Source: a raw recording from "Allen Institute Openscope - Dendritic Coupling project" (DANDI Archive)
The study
A two-photon mesoscope recorded two depths of a visual cortical area at once in awake, head-fixed mice free to run on a wheel. Mice were habituated to Gabor-patch sequences and natural movies, whose patterns were violated in later sessions. The collection was made to test whether coupling between apical dendrites and somata depends on how well visual input matches predictions.

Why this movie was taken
It is one recording of many, not chosen for what it shows, and may be uneventful. Female mouse 662470 (Rbp4-Cre;Camk2a-tTA;Ai93, 93 days old), posteromedial visual area, GCaMP6f in layer 5 pyramidal neurons (grey, brighter when calcium rises). Left: nominal depth 19 µm, aimed at apical dendrites. Right: 335 µm, aimed at cell bodies. A bright cell can ghost at the same spot in the other panel. Clip 0 to 50.18 s, 160 frames, about 0.32 s apart, each averaging 3 raw frames (9.5 Hz), so single 0.3 s images are barely resolved. Gabor sequences run throughout (four images then blank, every 1.5 s); violating sequences 7.8–13.5 and 34.8–40.5 s. Running speed about 0, with 1 cm/s at 35–37.5 s. Motion-corrected and denoised by the authors; fixed contrast per panel, gamma 0.7. Scale not recorded; view may be rotated or mirrored.

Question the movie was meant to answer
Does activity in either plane change over time, where, and does it differ between regular and violating sequences?

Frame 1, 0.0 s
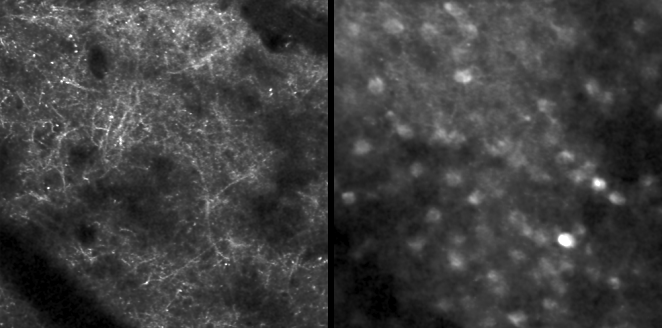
Layer 5 pyramidal neurons are the output cells of this visual area, and each spans both planes. Its soma collects mainly local and feedforward input on basal dendrites, while its apical dendrite climbs to a tuft near the brain surface, where feedback from other areas arrives. In other work, tuft input can trigger dendritic calcium spikes that promote burst firing, and back-propagating spikes can carry somatic activity up to the tuft. The experiment asks whether this exchange shifts when a learned image sequence is violated. GCaMP6f reports calcium entering through voltage-gated channels and, in dendrites, NMDA receptors, so it follows spiking with a decay of several hundred milliseconds.

The superficial plane shows a dense mesh of fine tuft branches and bright puncta, probably spines or processes crossing the plane, interrupted by unlabelled blood vessels. The large vessel there probably casts the dark corner at depth. In the deeper plane, scattered somata sit in hazy neuropil. Most are dim, consistent with low resting calcium, while one is very bright and a few nearby are moderately so. These may be firing, or may simply express more indicator; one frame cannot decide. The mouse is still and a regular sequence is running, so this is the baseline.

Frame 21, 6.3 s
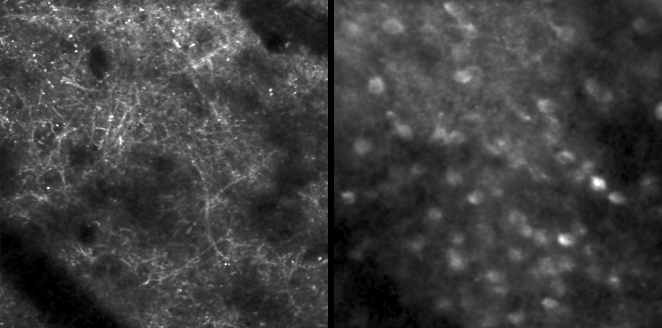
Individual layer 5 neurons are firing sparsely and at different times during the regular sequences. The brightest soma peaks near 0.6 s, then falls steeply by about 3 s to a level still above most neighbours. This settles the earlier question: much of its signal was activity, and the remainder may be weaker firing or high indicator expression. An upper soma flares at 2.2 s and again at 4.7 s, one at the lower left at 2.5 s and one near the lower edge at 2.8–3.2 s, each for about a second or less, as expected from brief bursts. The bright soma beside the dark region on the right dims, bursts to clipping at 4.4 s, and rises again more weakly at 6.3 s.

In the tuft plane, two different sets of branches take turns. Separated segments, mostly at the lower right, peak at 1.9 s and are dark by 2.5 s. At 2.8 s a branch on the left and oblique segments at the upper right light together, and the left branch is the last to fade. In other work on visual cortex, branches of one layer 5 tuft are almost always active together [PMC6974354], so each set is probably one tuft invaded by a dendritic or back-propagating spike. The second set follows the lower-edge soma, its best candidate owner, although no trunk is visible. All this precedes any violation, so it is baseline.

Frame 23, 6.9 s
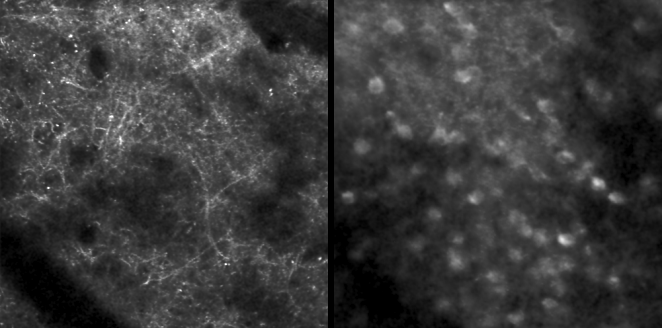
The layer 5 cells are mostly winding down from earlier activity, with no clear new somatic burst. The brighter soma of the close pair beside the dark region loses signal in both steps between 6.3 and 6.9 s, while its partner stays nearly constant. A soma at the far right edge fades too. Decline in selected cells argues against a shared focus or illumination change. It probably means firing has slowed or stopped, leaving pumps and exchangers to clear calcium as GCaMP6f releases it over several hundred milliseconds.

In the tuft plane, a thin oblique branch in the upper centre and some puncta near the top also dim, while most of the mesh holds steady. These may be ending dendritic transients, but overlapping timing alone does not tie them to the fading somata. The regular sequence is still running, so this decline is baseline fluctuation just before the first violation, and later dimming need not mean the violation caused it.

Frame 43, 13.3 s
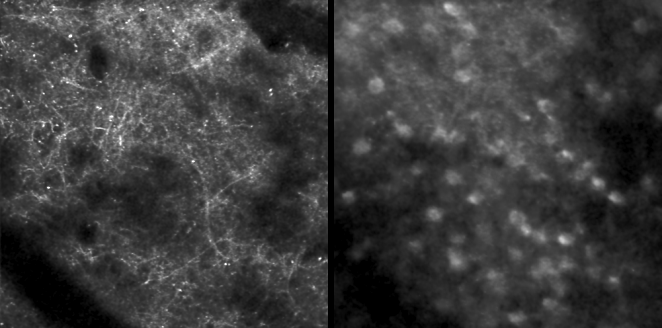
During the violating sequences, layer 5 output stays sparse, with single cells bursting at different times rather than the population answering together. A soma in the lower part of the deep plane flares at 8.8 s and is near its resting level by 10 s. An upper soma bursts at 9.5 s, one at the lower edge at 11.0 s, and one at the far right edge at 11.7–12.0 s. Such transients probably report brief bursts, but baseline held similar ones, so these do not show a violation response.

The first three bursts have no visible tuft counterpart. At 11.7 s, as the right-edge soma flares, a cluster of upper-central puncta, short pieces right of centre and a forked branch at the lower right brighten together, and most have faded by 12.3 s. The same upper puncta and the same soma also rose together at 6.3 s, before any violation, hinting that they belong to one cell. In a related Gabor design the unexpected image comes fourth in its sequence [PMC10860604]; here that would be near 11.7 s, too close for a clear visual response.

Other somata change slowly: a ring-shaped cell beside the bright soma strengthens over several seconds, as does one to its left, while the bright soma weakens. The surrounding fine processes hold nearly steady, so shifting tonic firing is more likely than depth drift.

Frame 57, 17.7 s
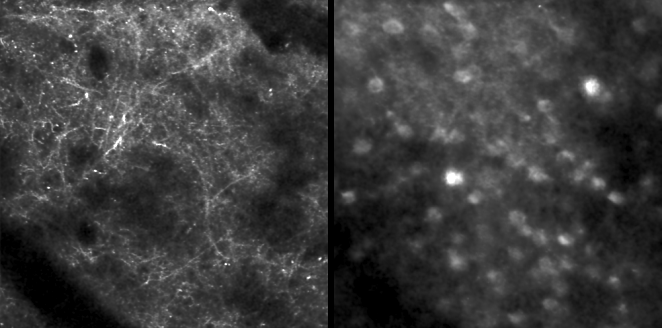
Layer 5 cells keep bursting one or two at a time after regular sequences resume at 13.5 s, and now tuft events accompany some bursts. One lower soma has flared by 13.6 s and decays to near its resting level by about 15 s; its rise comes so close to the last violating sequence that the two cannot be separated. Two upper somata brighten more modestly at 16.1 s, and neither episode has a clear tuft counterpart.

At 17.0 s a central soma bursts while several separated tuft segments light in the upper centre. By 17.7 s that soma and those segments have dimmed, two other somata are intensely bright, and a different set of branches is active, mostly left of centre. At 17.4 s both branch sets are partly lit, as expected if two tufts overlap in time. This paired switch is good evidence of coupling, probably back-propagating spikes or dendritic calcium spikes spreading through individual tufts. Without visible trunks or finer timing, the second set cannot be assigned to either of its two somata, nor the direction of spread determined.

This activity comes about 4 s after the violations ended and resembles the tuft events seen before them, so bursting and tuft events do not require a violation.

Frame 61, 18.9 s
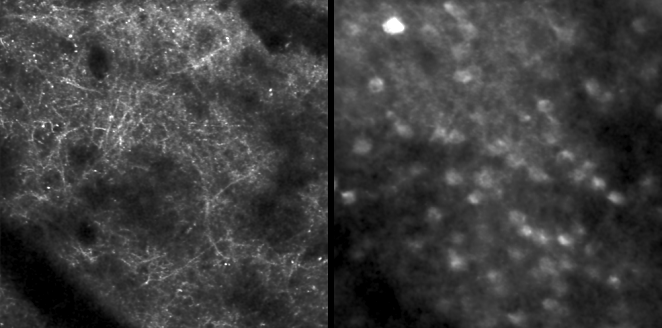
The burst pair shuts down and a different layer 5 cell takes over, so output passes between individual neurons rather than spreading through the population. Both somata that were intense at 17.7 s fade through 18.3 s to near their neighbours' level, as expected when firing stops and calcium is cleared. Their candidate tuft branches are already mostly dim at 18.0 s, ahead of the somata. If they belong to the same cells, thin dendrites, with more membrane per volume, may clear calcium faster, or somatic firing may have outlasted the dendritic event.

At 18.3 s a soma near the upper left flares from a dim ring and stays intense through 18.9 s, probably reflecting sustained or repeated bursting, although clipping hides its peak. A short branch at the tuft plane's right edge lights only at 18.3 s; its link to this soma is unproven, and no broad tuft event accompanies the soma. By 18.9 s a central soma and two lower ones brighten modestly. All this occurs during regular sequences.

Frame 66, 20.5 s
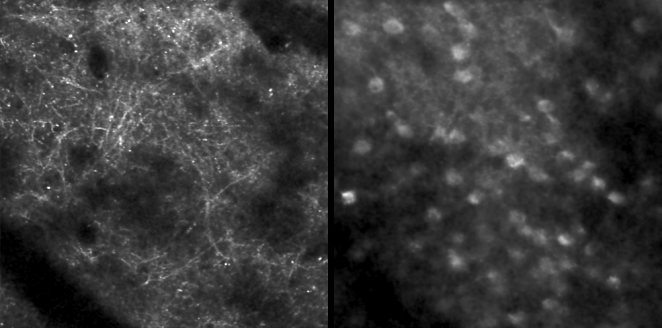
Layer 5 activity passes to new cells again, with a sharp burst in one and a stepwise calcium rise in another. The intense upper-left soma holds through 19.3 s, then falls to about a third of its rise by 19.9 s and to near rest by 20.5 s. That sequence suggests firing was sustained or repeated for about a second before it stopped and calcium was cleared. The central and two lower somata that brightened at 18.9 s also fade.

A different central soma jumps at 20.2 s and is already dimmer at 20.5 s, probably after a short burst, just as an upper soma begins to brighten. The soma at the left edge shows a small bump near 19.3 s, dips, then rises in two steps at 20.2 and 20.5 s, probably from a weak bout of firing followed by a stronger one.

The tuft mesh stays mostly steady; scattered puncta brighten at 20.2 s, but there is no clear multi-branch event during the central burst. Its tuft may lie outside the plane, or its spikes may not have invaded the tuft strongly. With regular sequences still running, these bursts need no violation.

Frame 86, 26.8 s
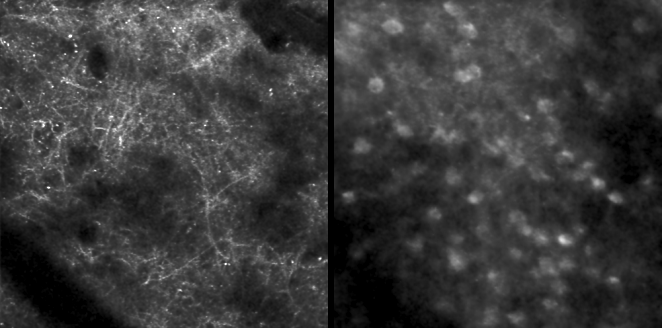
Layer 5 cells burst briefly in turn and then quieten, and one soma now offers a test of tuft coupling. The left-edge soma, bright at 20.5 s, dims by 21.5 s, flickers weakly near 21.8 s, brightens again at 22.7 s and is near rest by 23.7 s, probably separate bouts of firing. At 22.7 s several separated tuft segments light in the left half of the superficial plane; they are half as bright at 23.0 s and dark by 23.4 s. The first bout, about two-thirds as large, had no such counterpart. If these branches are its own, tuft recruitment varies from burst to burst, perhaps with burst strength: in visual cortex, small somatic events often fail to reach the tuft [PMC6974354]. Otherwise the timing is chance.

A different soma, in a close central pair, flares intensely at 21.1–21.5 s and is back near rest by 22.4 s, with no clear tuft event.

Activity is low at 23.7–24.9 s. The upper-left soma that was intense at 18.3–19.3 s then bursts to clipping at 25.6 s and decays within about half a second, again without a broad tuft event. A ring-shaped cell in an upper pair flares at 26.5 s, with only scattered puncta brightening in the tuft plane, and is fading by 26.8 s. Regular sequences continue, so none of this requires a violation.

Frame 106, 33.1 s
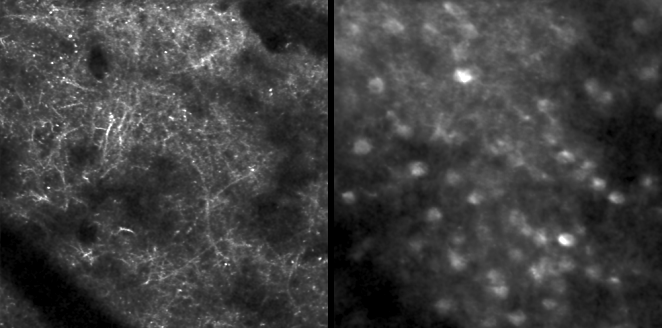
Layer 5 output falls to a low level for about two and a half seconds, then returns as bursts in a few cells, still before the second violation block. A diffuse glow at the upper left edge, probably a cell outside the focal plane, and a lower soma rise at 27.1–27.5 s, and a soma at the far right edge rises briefly at 27.5–27.8 s. Firing then looks sparse until 30.9 s, when two lower somata brighten; one of them strengthens to 31.2 s and a lower-edge soma follows at 31.6 s. The persistently brighter lower soma jumps at 31.9 s and clips at 32.2 s, probably a strong burst. By 33.1 s it has fallen only about half way, so calcium clearance is incomplete or some firing continues.

No broad tuft event occurs through this quiet spell or the strong burst. At 33.1 s several separated tuft segments light in the left half of the superficial plane, as one cell of the close upper pair flares and a left-central and lower soma brighten. This suggests one or more tufts joining a burst, but several somata are candidate owners. Somatic calcium alone therefore does not predict a visible tuft event.

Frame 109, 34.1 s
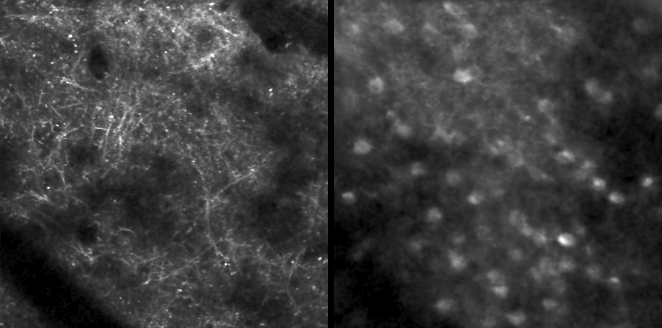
The tuft event seen at 33.1 s grows, then collapses, and its timing now narrows the candidate owners to two. The separated segments in the left half of the superficial plane peak at 33.5 s and are mostly dim by 34.1 s. The upper-pair cell has already fallen by 33.5 s, so it fits poorly. The left-central soma and the lower soma both rise from 33.1 to a peak at 33.5 s, along with the branches, and timing alone does not separate them. Two of these segments also lit at 2.2 s, when the lower soma rose modestly and the left-central one hardly changed, which leans slightly toward the lower cell. Either way a burst has probably invaded a tuft, though no trunk confirms it.

Other layer 5 cells fire in brief overlapping bouts. The lower soma loses most of its signal by 34.1 s, consistent with calcium clearance. A far-right soma and one on the left, different from the left-edge cell that fired near 22.7 s, peak at about 33.8 s, then fade.

At 34.1 s oblique branches near the upper vessel brighten modestly without a new somatic burst, possibly local dendritic calcium or a cell outside the deep plane. All this precedes the second violation block.

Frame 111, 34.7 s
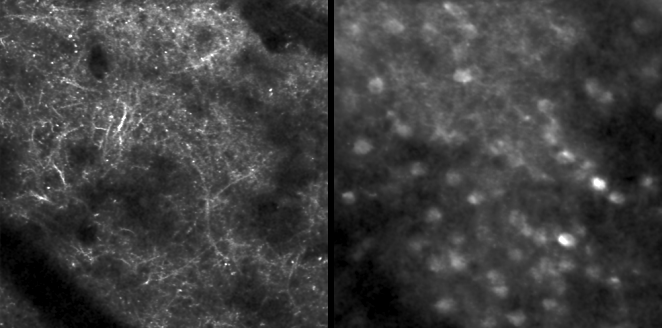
Two layer 5 cells are building up calcium together, and a tuft event joins late in their rise. The right-hand soma along the edge of the dark region climbs in two steps from moderate to intense, and the persistently brighter lower soma strengthens more gradually. Calcium is probably accumulating from repeated spikes faster than the cells clear it. The far-right soma fades over the same period, so the rise is cell-specific.

Several separated tuft segments in the left half of the superficial plane are quiet at 34.4 s and bright at 34.7 s. If they belong to the right-hand cell, somatic firing led, and the tuft may have been recruited only once the burst strengthened. However, two dimmer somata, one above it and one at lower left, brighten modestly on the tuft's schedule, so ownership is open.

The somatic rises began before the violation block at 34.8 s. The tuft event sits almost at its edge, probably too early for a visual response to it.

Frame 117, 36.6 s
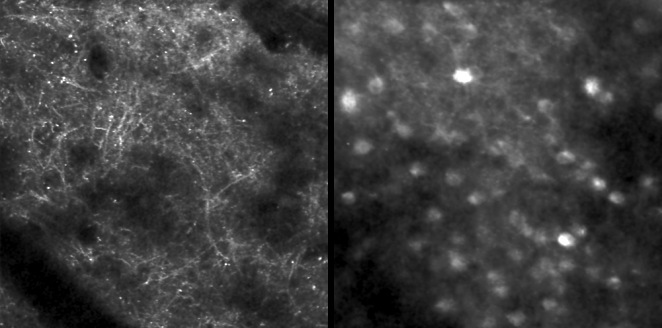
Three layer 5 cells fire almost together during the second violating sequence block, after about a second of only modest activity. A left-central soma and one of the close pair at the upper right rise moderately at 35.7–36.0 s. By 36.6 s an upper central soma, one at the upper left edge and the partner cell of that upper right pair have jumped, two of them already stirring at 36.3 s, probably with brief bursts. If sequences start every 1.5 s from 34.8 s, this falls shortly after a new onset. In a related Gabor design the unexpected image comes fourth [PMC10860604], about 0.9 s into a sequence; if so here, the trio precedes that image and follows the previous one by nearly a second. The mouse is also moving slightly, so visual drive and arousal cannot be separated, and one episode does not establish a violation response. No broad tuft event accompanies it.

The earlier tuft event keeps growing to 35.0 s, then falls by 35.3 s. The right-hand soma is already falling at 35.0 s, which weakens its claim. A lower-edge soma peaks and fades with the branches, making it a better candidate. The persistently brighter soma also flares to clipping then, but declines slowly, probably because continued firing offsets calcium clearance.

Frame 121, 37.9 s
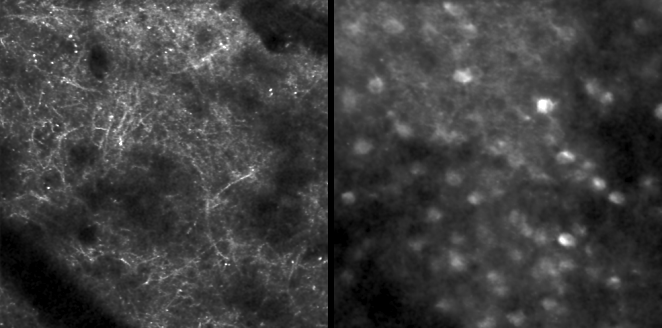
The trio of bursts ends cell by cell, and another layer 5 neuron then fires with a possible tuft counterpart. The upper central soma peaks at 36.9 s, then decays over about a second, while the upper-left-edge soma holds to 36.9 s and drops by 37.2 s. In the close pair at the upper right, one cell declines as its partner brightens at 36.9 s, and a soma at the far right edge peaks near 37.2 s. Firing is therefore staggered rather than fully synchronous, and calcium clearance probably explains the falls. The upper central soma's strong burst brings only a faint patch at its own position in the tuft plane, probably its ghost.

At 37.9 s a right-central soma jumps from a dim ring to intense, probably with a burst. Oblique branches in the right-centre and upper parts of the tuft plane brighten in the same step, consistent with a burst invading one tuft, though no trunk confirms ownership. If sequences start every 1.5 s, an onset near 37.8 s leaves very little time for a visual response. An unexpected fourth image near 37.2 s would leave about 0.7 s, so a late response to it cannot be excluded. Recorded movement has also ended by 37.5 s, so this burst did not coincide with running.

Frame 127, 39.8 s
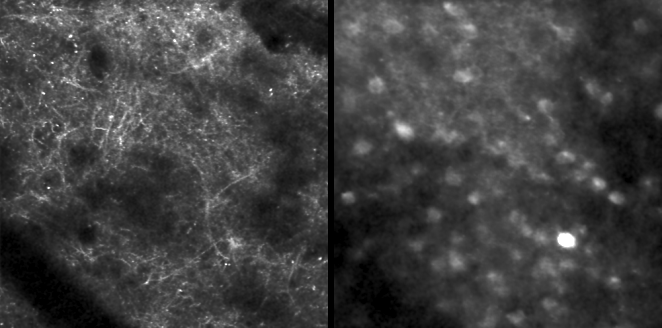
The right-central layer 5 cell stops bursting, and after a lull the persistently brighter lower cell fires hard. The right-central soma drops steeply to a dim ring by 38.5 s, while its candidate oblique tuft branches fade over the same period, consistent with calcium clearance and with their possible pairing. A small lower soma brightens modestly at 38.8–39.1 s, then returns toward rest.

At 39.4 s the brighter lower soma jumps to clipping and holds through 39.8 s, probably reflecting a strong or sustained burst. A left-central soma rises alongside it and is still climbing. The patch in the lower tuft plane, faint at 39.4 s and clear at 39.8 s, lies at the bright soma's own position, so it is probably that soma's ghost rather than tuft calcium. It brightens between the two frames while the soma is clipped, so the soma's calcium was probably still rising. The only possible dendritic counterpart is a short stretch near the top of the tuft plane that brightens modestly at 39.8 s, and it could belong to either cell.

A sequence onset may fall near 39.3 s, but the same cell flared at 32.2 s during regular sequences, so this burst is not evidence of a violation response.

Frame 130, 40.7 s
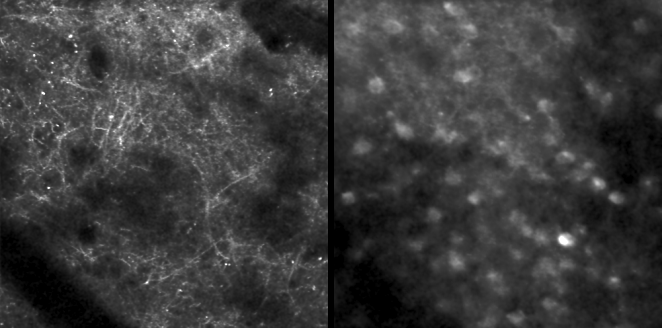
Both layer 5 cells that burst at the end of the second violation block are now clearing calcium, and no new cell clearly takes over. The left-central soma, still climbing at 39.8 s, drops sharply by 40.1 s and reaches a modest level by 40.4 s, so its burst was probably brief. The persistently brighter lower soma falls more gradually and still has a clipped core at 40.7 s, probably because of a larger calcium load or some continued firing.

The patch in the lower tuft plane fades with the lower soma, as expected of its ghost. Because that ghost is not clipped, its weakening by 40.1 s suggests the soma's calcium was already falling while its own signal was saturated. The tuft branches otherwise hold nearly steady, so this strong burst again lacks a broad tuft event.

Violations end at 40.5 s, but the decline began earlier, so the return to regular sequences did not cause it.

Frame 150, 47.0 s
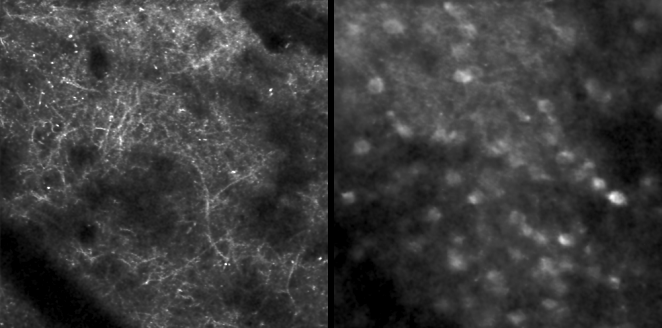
Layer 5 cells keep bursting after regular sequences resume, usually one at a time, and the two planes show different relationships. At 42.3 s a left-central soma and the right-hand soma beside the dark region jump together. The left-central cell stays clipped to 42.9 s, and only then do several separated segments light in the left half of the tuft plane, going dark by 43.6 s while the soma decays. This is the cell that burst more weakly at 39.8 s without a broad tuft event, so its tuft was probably recruited late in a stronger, sustained burst. Neither it nor these branches are those active at 33.5 s.

At 44.8–45.1 s an upper central soma clips, and two short tuft segments near the top light with it. The same soma clipped at 36.6–36.9 s without them, so burst size alone may not decide tuft recruitment.

At 45.8–46.1 s the most extensive tuft event so far fills a long branch and separated segments in the lower right, yet only two edge somata rise, weakly. In visual cortex almost every tuft event has a somatic partner [PMC6974354], so its soma probably lies outside the deep plane. By 46.4 s it has nearly ended, and at 47.0 s the lower cell of the pair beside the dark region is bright, with only short, scattered tuft segments lit. Strong bursts thus occur with or without visible tuft events, and no violation is needed.

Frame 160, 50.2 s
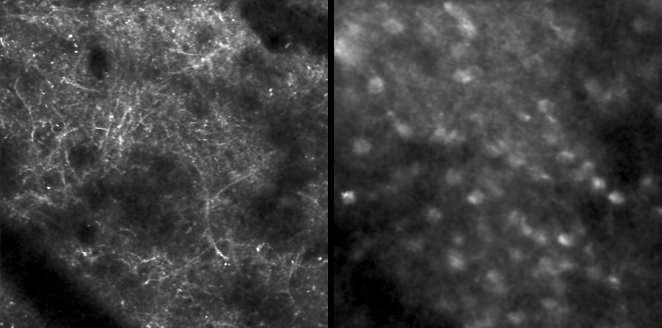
Layer 5 output peaks briefly, quietens for under two seconds, then the movie ends on a new somatic rise and a scattered tuft event. The lower cell of the pair beside the dark region clips at 47.3 s, while a few short separated segments in the upper and right parts of the tuft plane peak in the same frame, consistent with a burst reaching one tuft. The cell then dims to near rest by about 48.9 s, as firing slows and calcium is cleared, and its partner changes much less. The tuft mesh is quiet from 48.0 to 49.5 s.

At 49.9 s the left-edge soma jumps as separated tuft segments light at the far left, lower centre and near the upper vessel; both are weaker by 50.2 s. The branches that lit with this soma at 22.7 s stay almost dark, so these frames do not support that pairing, and the wide spread suggests more than one tuft. A diffuse glow at the upper left edge, which rose at 48.0 s, sank and is strongest at 50.2 s, probably comes from a cell outside the focal plane and is another candidate.

Regular sequences are running, so these events need no violation. Across the clip both planes change in scattered, cell-specific bouts. Somatic bursts were sparse in the first violation block and frequent in the second, so no consistent difference from regular sequences appears.

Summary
Layer 5 pyramidal neurons send output from deep somata while their apical tufts collect feedback near the surface. Calcium entering during spikes lights GCaMP6f, and pumps and exchangers then clear it. Throughout the movie the neurons fired sparsely, in cell-specific bouts lasting from under a second to a few seconds. One lower soma was bright at 0.6 s, faded by about 3 s, and flared again at 32.2, 35.0 and 39.4 s. Two somata were intense at 17.7 s while several tuft branches were lit, then activity passed to other cells. Output was low around 24 s and again from about 28 to 30.5 s. Separated tuft segments lit at 1.9, 2.8, 11.7, 17.0–17.7, 22.7, 33.1–33.5, 34.7–35.0, 42.9, 45.8–46.1 and 49.9 s, often alongside a somatic burst and mostly on different branches each time, as expected if different tufts take turns. This probably reflects spikes invading tufts or dendritic calcium spikes, but no visible trunk assigns branches to somata. Many bursts had no visible tuft counterpart.

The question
Partly answered. Activity clearly changes in both planes: somata scattered through the deep plane burst at different times (9.5, 17.7, 33.1, 37.9 s), and separate branches flare in the tuft plane, often in its left half (17.7, 33.5, 42.9 s). There was no consistent difference between regular and violating sequences. Counting clear somatic transients gives about 1.3 per second in violating and 0.9 in regular sequences, but the first block was quiet (0.7) and the second busy (1.9). That surge began before the second block and overlapped slight movement, and windows of the same length placed elsewhere in the clip gave as many about one time in seven. Overall tuft activity was similar in both conditions. Another session of the same mouse, without violations but with some running, swung as widely. The near-synchronous trio (36.6 s) came too early in its sequence to answer a fourth-place unexpected image, if the order matches a related design [PMC10860604]. Two short blocks cannot exclude a modest effect; traces aligned to image onsets over many trials are needed.

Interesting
1. Tuft recruitment may vary between bursts of one cell. The left-edge soma brightened without a tuft event at 20.5 s but with one, and more strongly, at 22.7 s. The left-central soma did the same at 39.8 and 42.3–42.9 s, its branches lighting two frames after its burst began. Burst strength could explain both, since in visual cortex about 40% of somatic events, mainly small ones, fade before the tuft [PMC6974354]. However, the upper central soma clipped at both 36.6–36.9 and 44.8–45.1 s, and short segments lit only the second time, so coincident tuft input may also gate invasion. Confidence is low to moderate because branches are unassigned and the left-edge soma's last burst (49.9 s) lit other branches. Sparse labelling with a reconstructed trunk, plus fast imaging, would test it.

2. The extensive tuft event at 46.1 s had only weak rises in two edge somata. It could be a dendritic spike with little somatic output, but tuft events without a somatic partner are rare in other work [PMC6974354], so a soma outside the plane is more likely. Its forked lower-right branch also lit at 11.7 s with a right-edge soma, yet stayed dark when that soma burst at 37.2 s. The event itself is clear, its owner uncertain. Volumetric imaging or tracing the branches to their soma would decide.

3. The persistently brighter lower soma decayed over many seconds after its strong flares. This could reflect tonic firing or slow calcium handling. Lateral drift was negligible and neighbouring cells did not follow, but depth drift and indicator level may still contribute. Confidence is low to moderate; cell-attached recording with a calcium-insensitive reference fluorophore would separate these.

